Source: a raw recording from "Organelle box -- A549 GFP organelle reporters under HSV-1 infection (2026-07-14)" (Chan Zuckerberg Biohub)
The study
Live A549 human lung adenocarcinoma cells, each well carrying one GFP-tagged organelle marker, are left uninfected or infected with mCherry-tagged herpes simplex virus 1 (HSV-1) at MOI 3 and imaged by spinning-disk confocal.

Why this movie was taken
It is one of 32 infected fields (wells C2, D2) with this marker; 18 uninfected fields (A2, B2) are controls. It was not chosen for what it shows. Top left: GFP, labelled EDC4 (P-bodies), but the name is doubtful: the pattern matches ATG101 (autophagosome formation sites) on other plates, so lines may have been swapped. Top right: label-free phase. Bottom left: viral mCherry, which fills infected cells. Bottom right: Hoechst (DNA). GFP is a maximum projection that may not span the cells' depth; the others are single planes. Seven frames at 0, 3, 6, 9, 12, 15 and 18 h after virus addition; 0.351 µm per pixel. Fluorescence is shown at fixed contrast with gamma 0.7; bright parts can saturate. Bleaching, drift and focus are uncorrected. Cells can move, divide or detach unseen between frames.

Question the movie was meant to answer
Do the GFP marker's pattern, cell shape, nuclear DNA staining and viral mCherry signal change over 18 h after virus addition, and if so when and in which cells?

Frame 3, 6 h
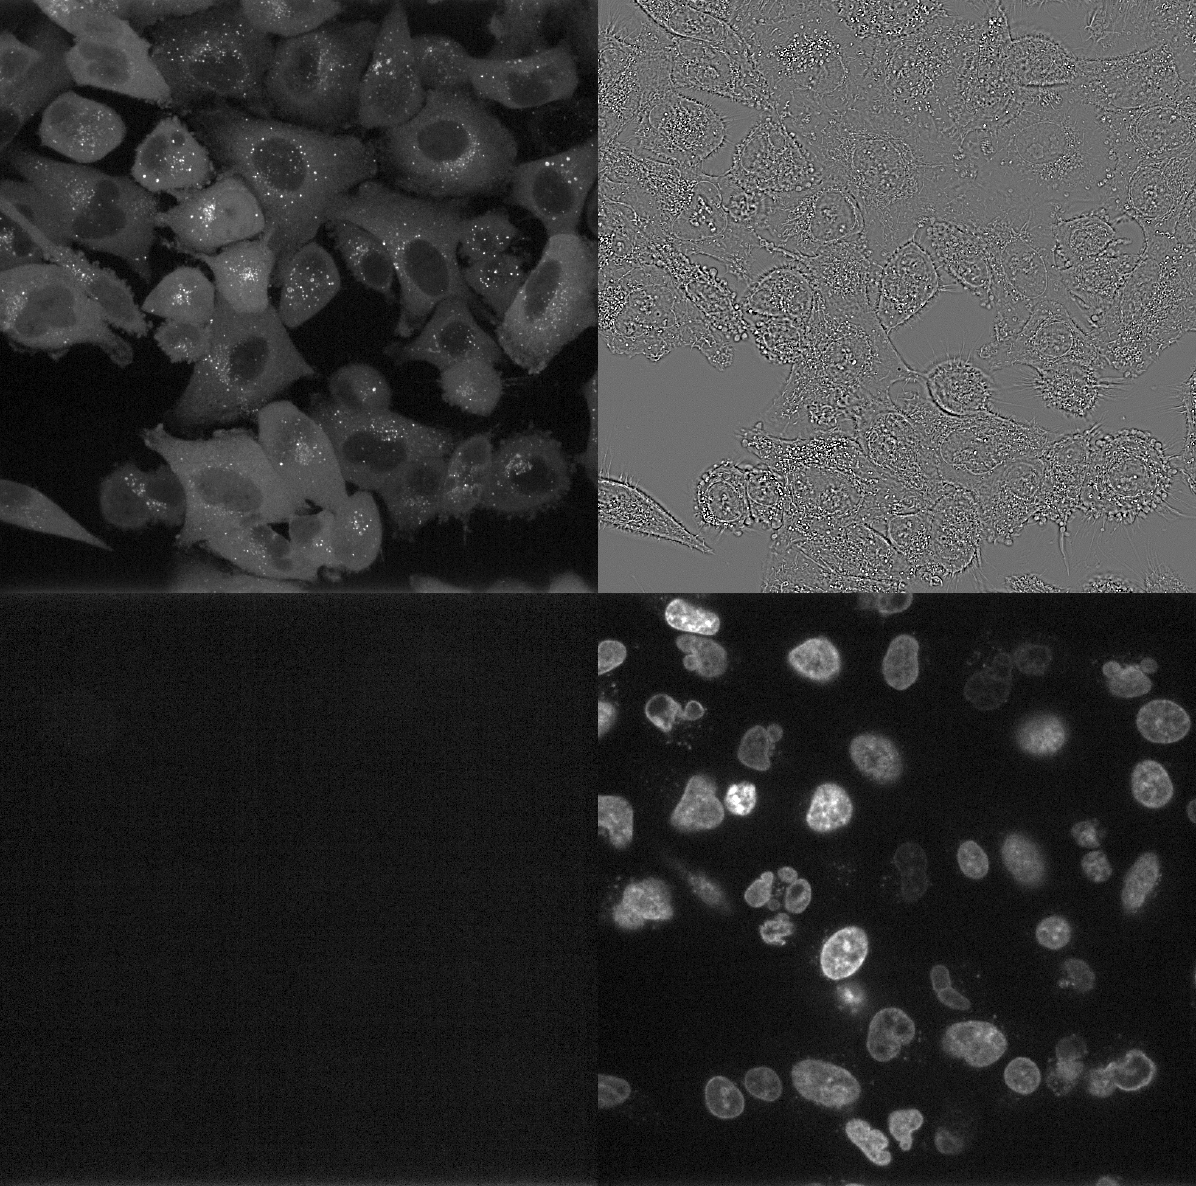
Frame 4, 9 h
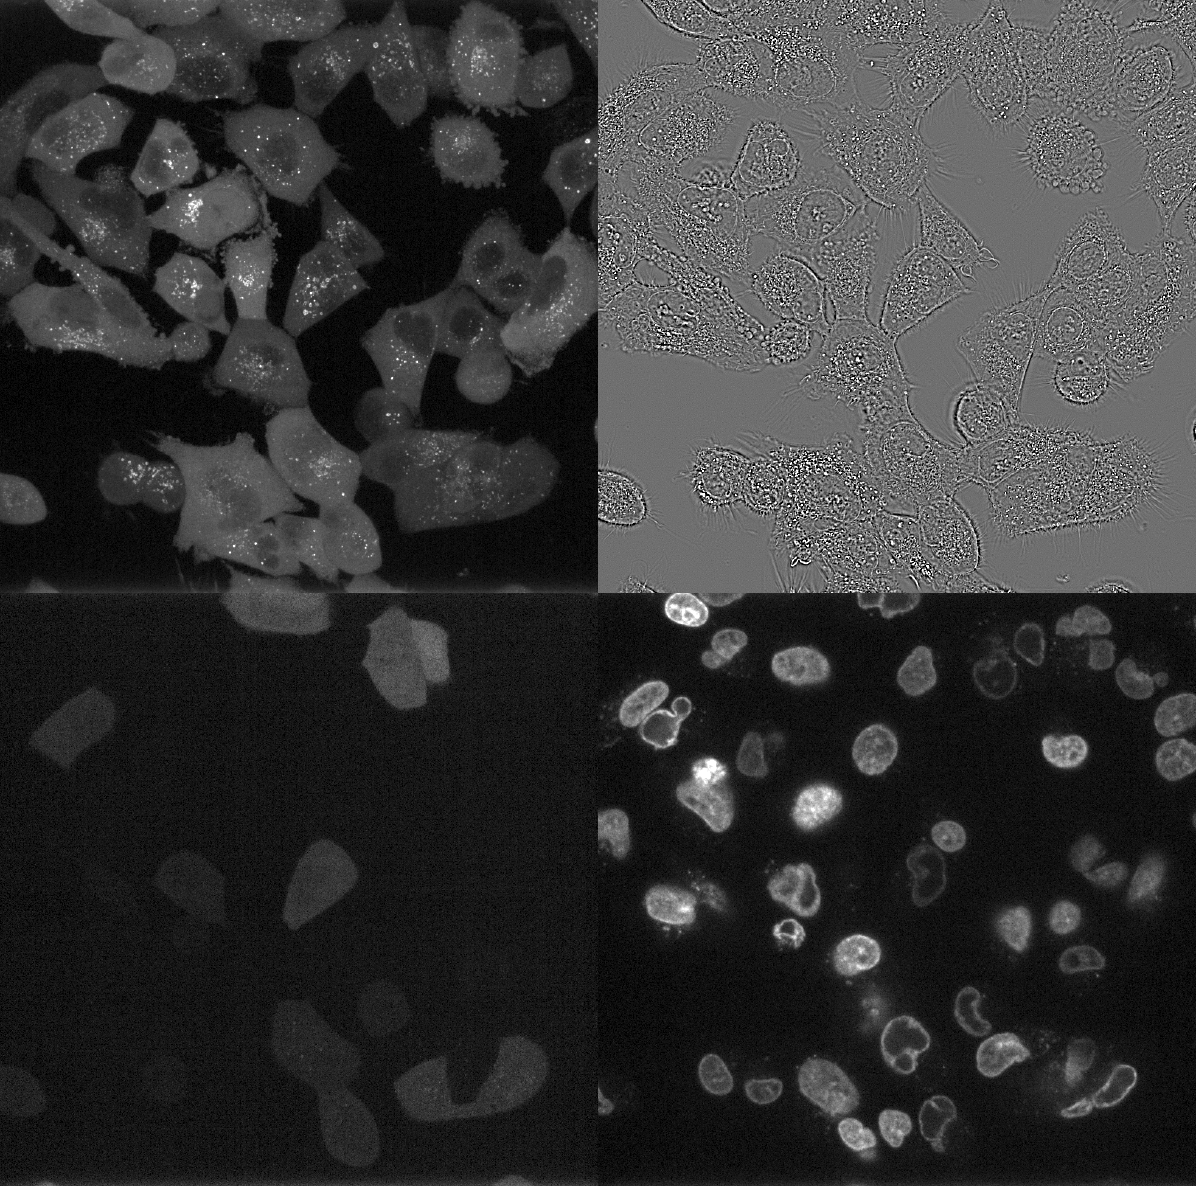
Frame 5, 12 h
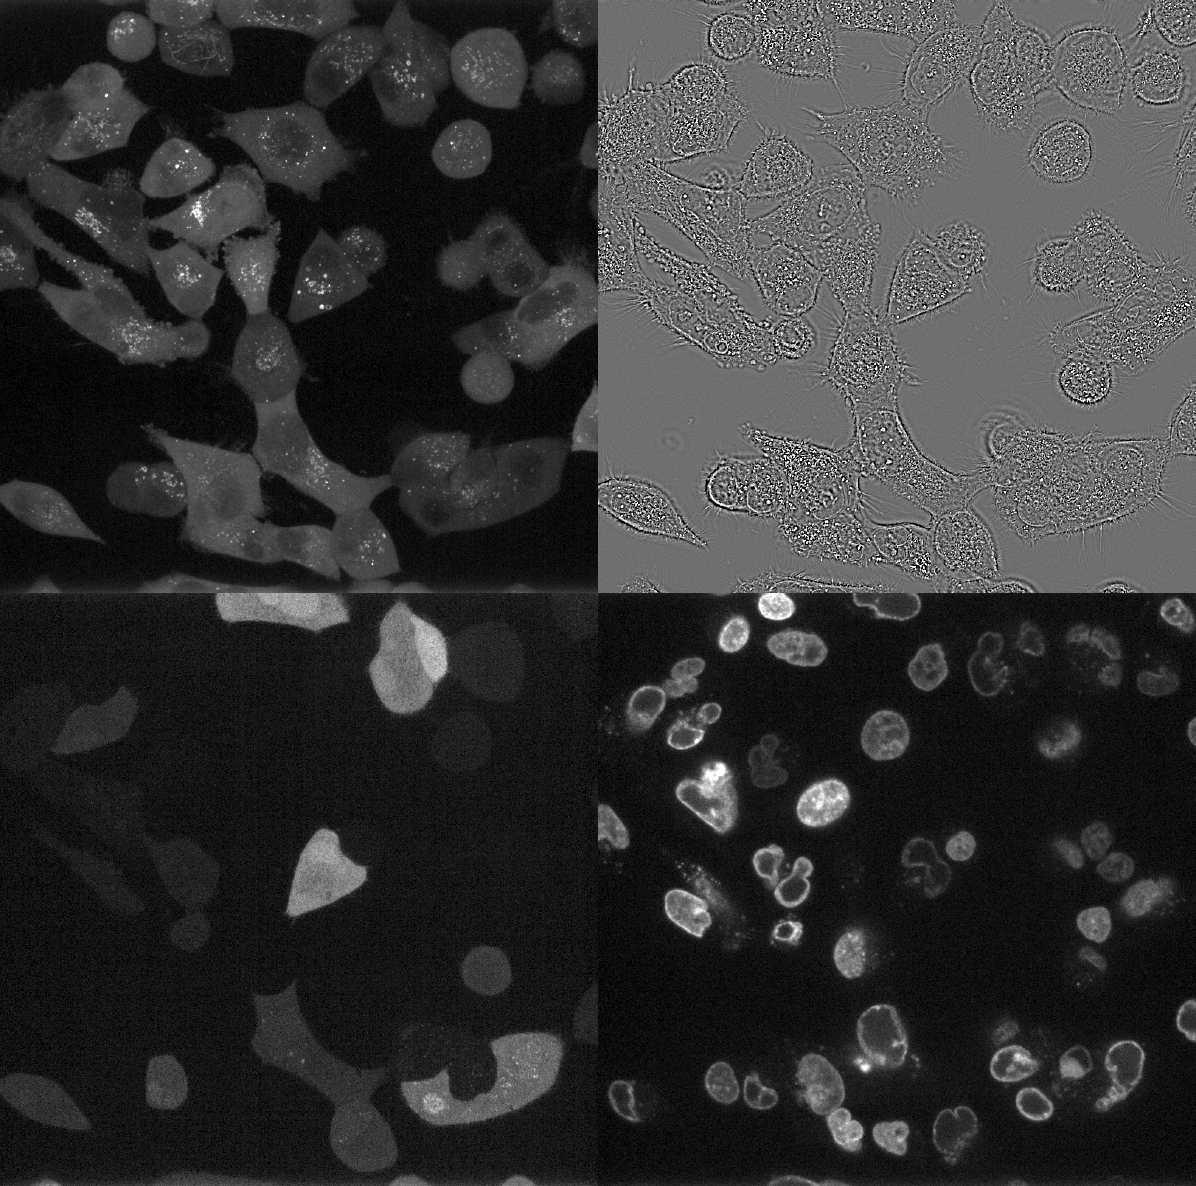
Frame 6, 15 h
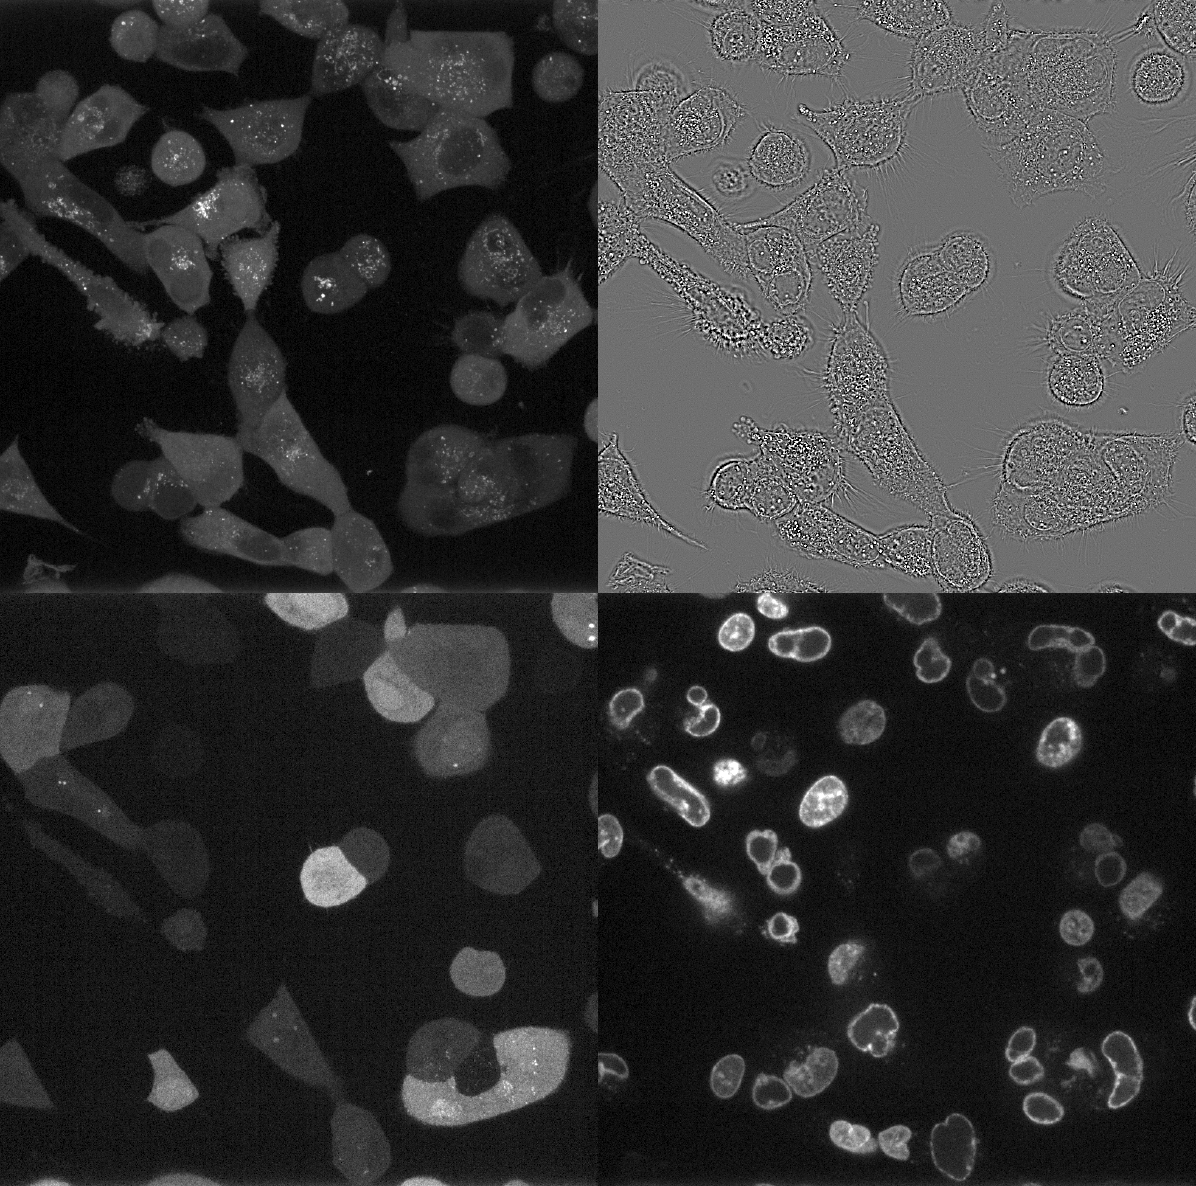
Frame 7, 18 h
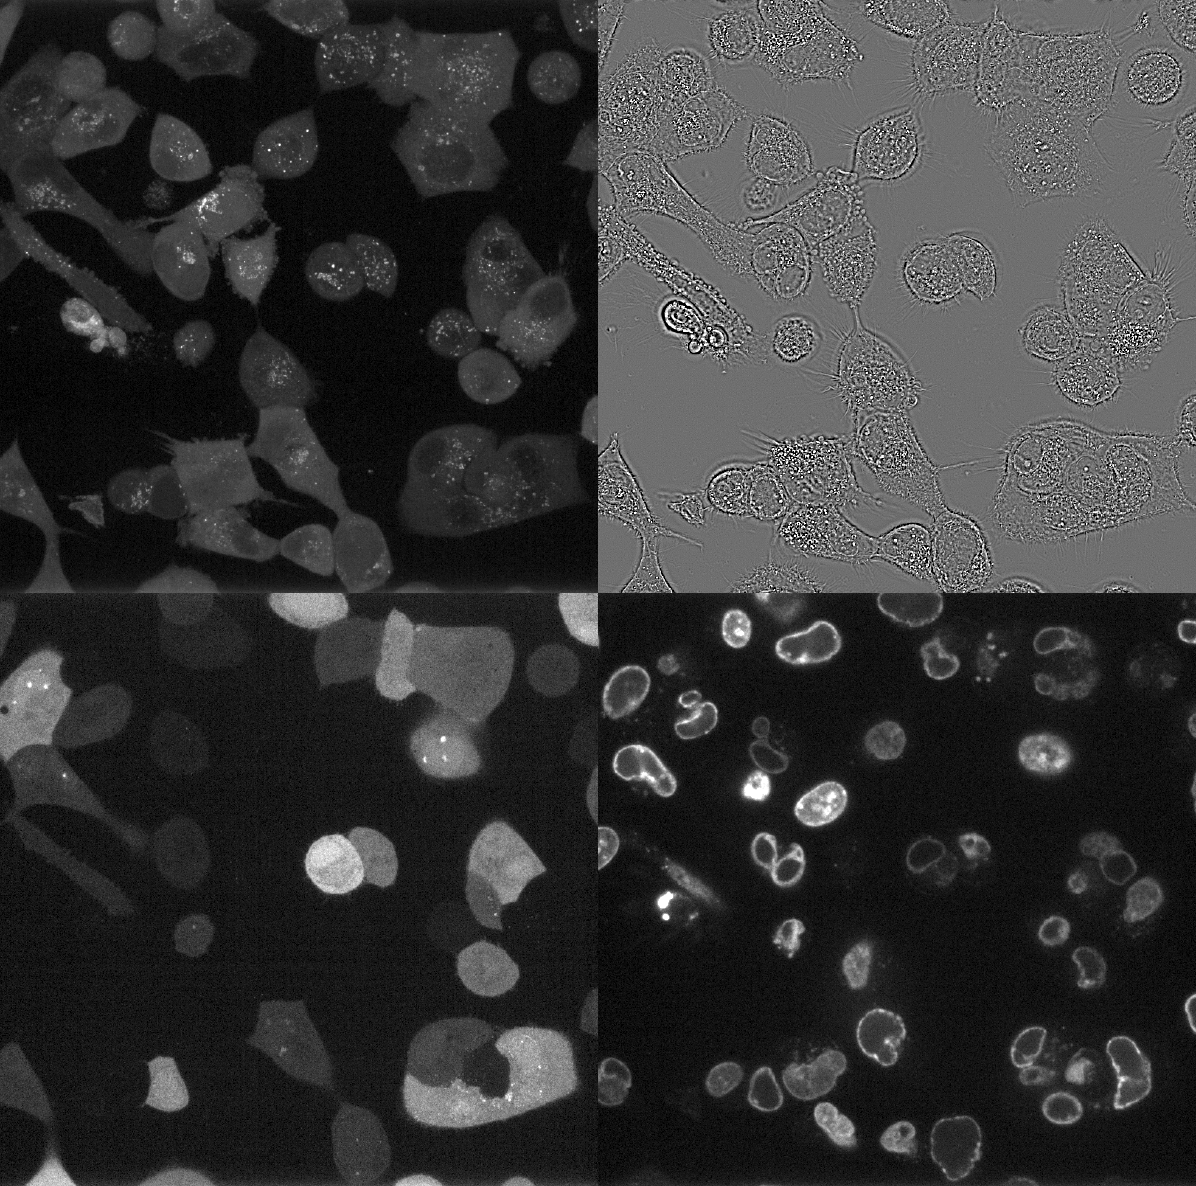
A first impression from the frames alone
A satellite nucleus and separate nuclear lobes become hollow alongside the main nucleus. In the upper-left cell a small round DNA body beside the main nucleus shows a thin Hoechst rim around a dim centre, as the main nucleus does, and both persist to 18 h. The lobes of a second cell also turn into adjoining rings at about the same time. If the bodies are truly separate, each must have received viral genomes or be emptied of chromatin by a process shared through the cytoplasm. If thin bridges join them, compartments may extend between lobes. Whether HSV-1 can replicate inside a micronucleus-like body is not answered by the background. Separation and viral content are inference.

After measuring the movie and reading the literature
Nuclear side bodies hollow out during herpes infection
In lung cancer cells infected with herpes simplex virus, some small side bodies and lobes of the nucleus lose DNA stain from their centres and keep a bright rim, as the main nucleus does; most touch or join the main nucleus in the image, so whether any is a separate compartment is untested.

The test that would decide this, a z-stack with lamin and ICP8 or viral DNA, cannot be run here: Hoechst is one plane. Whether the side bodies are separate, or hold virus, is therefore untested.

HSV-1 replicates in the nucleus and, as its compartments grow, pushes host chromatin to the edge, so DNA stain turns from a disc into a ring (PMC6832731). The first reader asked whether small side bodies do so as separate compartments.

The hollowing is seen. In the upper-left cell, what looks like a filled bud at 3 h is a thin ring from 6 to 18 h. Its centre is 0.28-0.37 of its rim, and the main nucleus gives 0.17-0.34. Both change within one 3-h interval, before mCherry is clear. The lobes of a second cell follow, with clear rings by 12 h.

Across four infected fields, 10 of 18 late side bodies or lobes have a median ratio below 0.5, against 0 of 7 in control A2_3. The bodies were picked by hand, unblinded, in two infected wells and one informative control field. Eight infected bodies did not pass, and shifting the measuring point makes ranges overlap, so the size of the difference is rough. Focus matters: one lobe went from 0.24 to 0.82 between 15 and 18 h. The movie shows Hoechst as one plane, not a projection, so overlap from projection cannot make these rings; blur could merge two touching rims, and a bridge above or below the plane would be missed.

I tested joining in the plane. Fourteen of 18 bodies are linked to the main nucleus at 0.69 or more of the dimmer rim, while ten pairs of nuclei separated by a gap gave 0.05-0.18. But two abutting uninfected bodies gave 0.93, so the test does not tell joining from touching. Four bodies have weak links (0.25-0.52), three of them hollow. These go against continuity for every body.

My explanation is known margination in nuclei already lobed or budded, with connected interiors (about 60%). Closed bodies with their own virus remain possible (about 22%). Some bodies look filled beside a hollow nucleus (0.88 and 0.92), as would be expected if some were closed and lacked virus, but focus could do it.

The record has no paper and says nothing of this. Searches for micronuclei with HSV-1 gave no direct report. What is left as new is a case of a known change in oddly shaped nuclei.

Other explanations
1. Closed, separate bodies, each with its own viral genomes and compartment (about 22%). For: 3 of 10 hollow bodies have no strong link in the plane; several bodies of one D2_6 cell lie over mCherry-bright areas. Against: the named body looked like a bud at 3 h; no lamin, ICP8 or viral DNA marker; one plane.
2. Separate bodies emptied by a shared process without local viral DNA (about 8%). For: hollowing of body and nucleus within one 3-h interval. Against: some bodies look filled beside a hollow nucleus (D2_9 (97,430) 0.88, D2_6 (430,350) 0.92), though focus could cause that. Not tested.
3. Focus, blur or selection (about 7%). For: hand-picked; one main-movie lobe read 0.24 at 15 h and 0.82 at 18 h; centre-shift ranges overlap (named body up to 0.63, lowest control 0.58). Against: medians separate and the named ring persists for five frames.
4. Early cell death (about 3%). Against: dying nuclei are expected to be bright and condensed; these keep a dim centre and thin rim to 18 h.

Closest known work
Nearest opened: PMC6832731 (passages), live Hoechst imaging of HSV-1-infected Vero cells; compartment growth and chromatin relocation to the periphery are concurrent. Same: dim centre, bright rim. Differs: no match for 'micronucle' or 'lobe'. What is left as new is only the display of this in side bodies and lobes of A549 nuclei.
PMC5378911 (passages): marginated chromatin with capsid channels; no 'micronuc' match.
PMC13757682 (passages): review; margination described; returned passages do not treat micronuclei or blebs.
PMC8673650 (word search): no match for micronuclei or lobes.
PMC7948757 (passages): chromatin displacement and larger nuclei; no match for micronuclei or multinucleate cells.
PMC3206950 (abstract only): interphase micronuclei on a thin chromatin stalk; HSV-1 not mentioned in the part seen.
Margination in every nucleus of multinucleate herpes cells is textbook cytology, recalled and not checked in a paper (a check gave reports I did not open).

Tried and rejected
Decisive tests that cannot be run: z-stack of Hoechst with lamin, and ICP8 or viral DNA in the side body. GFP could not test bridges (maximum projection).
Corrected from the first draft: 'nine control bodies' were nine measurements in three frames, with likely repeats; now seven bodies in one frame. '11 of 18' became 10 of 18 with shifted centres: C2_6 (450,230) rose from 0.29 to 0.57.
Segmentation did not isolate side bodies (0-4 small objects per frame, many reading near 1 in infected fields too), so it does not support the claim about them; large nuclei did hollow (ratio <0.7: C2_6 1 of 29 at 0 h, 18 of 25 at 18 h; at most 3 in any control frame). Ray measure in a check rejected for misplaced centres.
An mCherry-low lobed nucleus in D2_9 read 0.29 in its main part and 0.72 (median) in its bud; its infection state is unknown. D2 movies have six frames and an unknown missing time, so their timing was not used.

